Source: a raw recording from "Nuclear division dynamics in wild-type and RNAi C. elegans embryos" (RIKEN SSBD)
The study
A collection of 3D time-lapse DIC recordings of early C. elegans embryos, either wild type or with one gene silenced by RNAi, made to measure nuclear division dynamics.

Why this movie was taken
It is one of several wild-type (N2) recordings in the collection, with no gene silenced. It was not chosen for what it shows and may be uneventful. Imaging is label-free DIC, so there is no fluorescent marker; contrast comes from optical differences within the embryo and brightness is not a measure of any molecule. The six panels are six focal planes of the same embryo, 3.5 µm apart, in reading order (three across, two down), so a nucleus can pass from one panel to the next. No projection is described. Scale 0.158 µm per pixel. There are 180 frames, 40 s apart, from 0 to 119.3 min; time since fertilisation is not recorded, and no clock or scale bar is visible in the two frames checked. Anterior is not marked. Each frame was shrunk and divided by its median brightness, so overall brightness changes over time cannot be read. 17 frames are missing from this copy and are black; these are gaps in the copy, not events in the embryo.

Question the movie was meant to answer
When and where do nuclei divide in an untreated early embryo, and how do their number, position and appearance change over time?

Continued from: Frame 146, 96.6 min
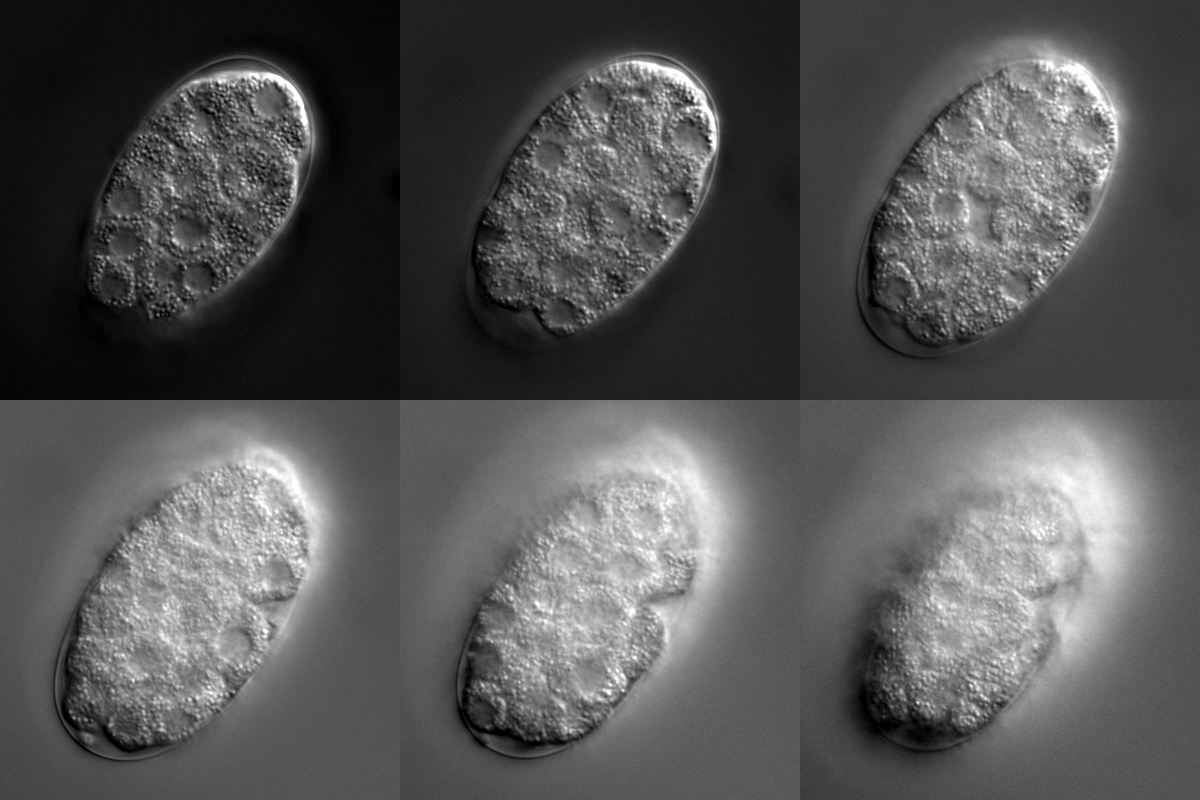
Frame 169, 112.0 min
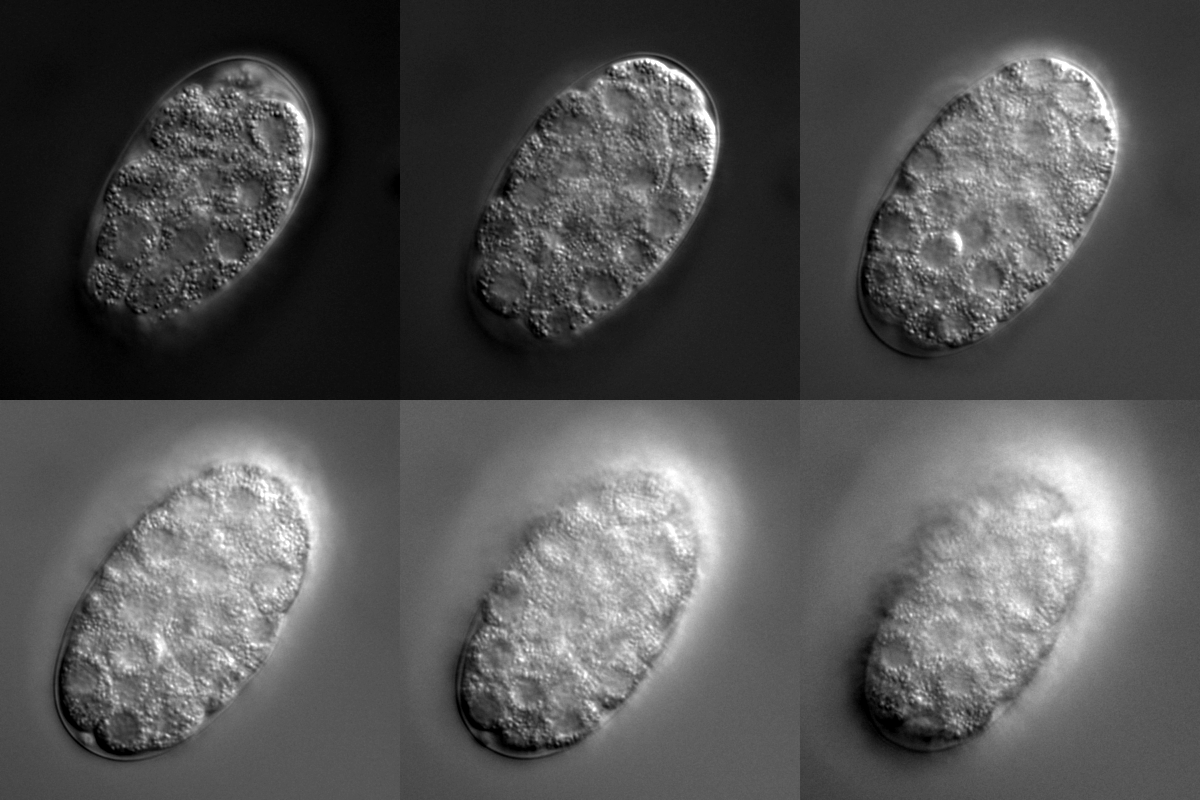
The MS lineage divides again and the ventral surface closes, before the AB lineage starts its seventh mitosis. Between 98.0 and 100.7 min deep ventral cells, probably MS granddaughters, lose their sharp nuclei, round up and separate by clefts, about 25 min after the previous MS round. The ventral outline smooths again between about 104 and 109 min. Cells flattening after division probably contribute, along with neighbours sealing over ingressed cells.

In the second plane a small nucleus near Ep's former position grows from about 3.7 to 4.5 µm by 100.7 min, consistent with a gut granddaughter rebuilding its nucleus.

Many AB nuclei stay sharp through 106.6-109.3 min, but several shallow nuclei stretch or blur from 110.0 min, consistent with early mitosis. About 24 min have passed since the sixth round, similar to the previous interval, and many nuclei remain sharp, so the round is not tightly synchronous. Shallow posterior-dorsal cells, possibly C descendants, draw away from the shell from about 104 min, and notches cut the dorsal outline by 112.0 min, probably from mitotic rounding.

A refractile crescent appears in the third plane from about 110 min, at the edge of a central granule-poor region. It is probably an intercellular gap. An internalised polar body is less likely, because in other work the second polar body is engulfed about 5 min after the four-cell stage (PMC11581207).

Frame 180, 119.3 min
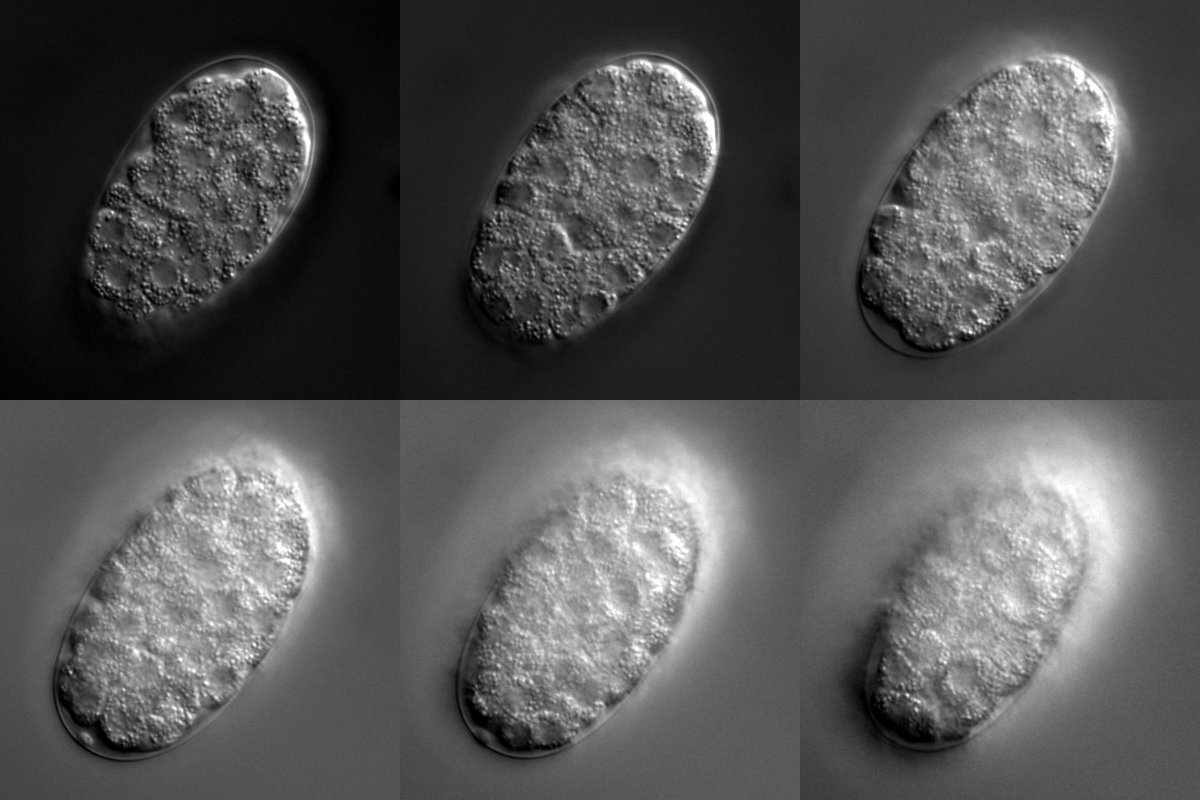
The AB lineage has gone through much of its seventh mitosis and is rebuilding nuclei; a complete round would give 64 AB cells. Large shallow nuclei fade by about 114.6 min, consistent with envelope breakdown. Smaller, sharper discs populate the first two planes by 118.0-119.3 min, consistent with division and nuclear reassembly. Some regions still lack clear nuclei, so the round is probably not synchronous, and individual sister pairs cannot be traced. A shallow posterior cell, probably a C or D descendant, also divides: its nucleus stays sharp until 112.7 min, stretches at 113.3, and two smaller nuclei take its place by 114.0-115.3.

Surface cells bulge apart from about 113 min, opening a dorsal cleft roughly 3-4 µm deep near mid-length that persists in the shallow plane to 119.3 min. Mitotic rounding probably starts it, since it appears as the shallow nuclei fade. Its persistence may reflect later divisions or continuing cell movements.

The large nucleus beside the refractile crescent fades between 113.3 and 116.0 min. If it entered mitosis rather than left focus, it was probably not a gut granddaughter, since that would be too soon after the gut division near 97 min. From about 114 min an elongated refractile gap with a bright edge runs between cells one plane shallower and lasts to the end, which supports an intercellular space rather than an engulfed body.

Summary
The zygote combines rapid, nearly synchronous AB cycles with unequal divisions that delay the posterior lineages. Its pronuclei, touching at 0 min, centred and rotated within 1.3 min. The first division, complete by 8.0 min, left a larger AB and a smaller P1. AB divided about 2 min before P1, giving four cells by 22.0 min. AB's daughters divided near 33 min, EMS near 37 and P2 near 40, making eight cells by 42.0 min. In other work, PAR polarity sets these asymmetries through dynein pulling and cell-cycle regulators, none of which is visible here.

Further AB rounds began near 47, 62-65, 86-88 and 110-112 min. MS divided near 53-54 min, E near 55, C near 59 and P3 near 65. MS's daughters divided at 72-75 min, giving about 26 cells, and C's at 81-83. E's daughters moved 6-7 µm inward between about 65 and 93 min and entered mitosis at 94-95 min, consistent with gastrulation. Deep ventral cells, probably MS granddaughters, rounded and divided near 98-101 min. By 119.3 min many small nuclei filled the embryo; 64 AB cells would require a complete seventh round, which was not confirmed.

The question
The movie answers this partly: clearly to eight cells, with most divisions still traceable to about 26, then progressively less well. Nuclei repeatedly re-formed small beside new boundaries, swelled, moved toward cell centres and lost their outlines at mitosis; P1's overshot its centre posteriorly and came back. The frames at 8.0, 19.3-22.0, 32.7-34.7 and 36.7-42.0 min show the order AB, P1, then AB's daughters, EMS and P2. Division axes ran lengthwise, through the depth, or obliquely. The 46.7-65.3 min frames support eight AB cells and the order MS, E, C, P3; the 78.0 and 88.0 min frames show dispersed nuclei and looser synchrony. Late identities and counts are inferred, because six planes, label-free contrast and 17 missing frames prevent complete tracing.

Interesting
1. AB rounds were about 13-16 min apart early, then 23-24 min. In other work intervals lengthen gradually in every founder lineage, and longer cycles go with smaller cells (PMC4309120). Gap phases or slower replication may contribute. I am fairly sure of the lengthening, not its cause. PCNA and histone reporters with lineage tracing would time S phase and mitosis; checkpoint mutants would test one mechanism.

2. E's daughters stayed in interphase for about 40 min while moving inward, whereas MS's daughters divided after about 20 min. This suggests that cycle delay and ingression are coordinated. Published cycles are 40-42 and 22-24 min, and wee-1.1 mutants shorten the gut cells' cycle (PMC4152275). I am fairly sure of the delay and inward shift, but only moderately of complete covering. Membrane and myosin reporters in wild-type and *wee-1.1* embryos would test whether the delay is needed.

3. A refractile crescent appeared beside an interior nucleus near 110-112 min, and an elongated gap lay in the second plane from about 114 to 119.3 min. An intercellular gap is the likelier reading, because the second polar body is normally engulfed about 5 min after the four-cell stage (PMC11581207), far earlier than this. Confidence is low to moderate. Membrane and histone markers would distinguish the two.

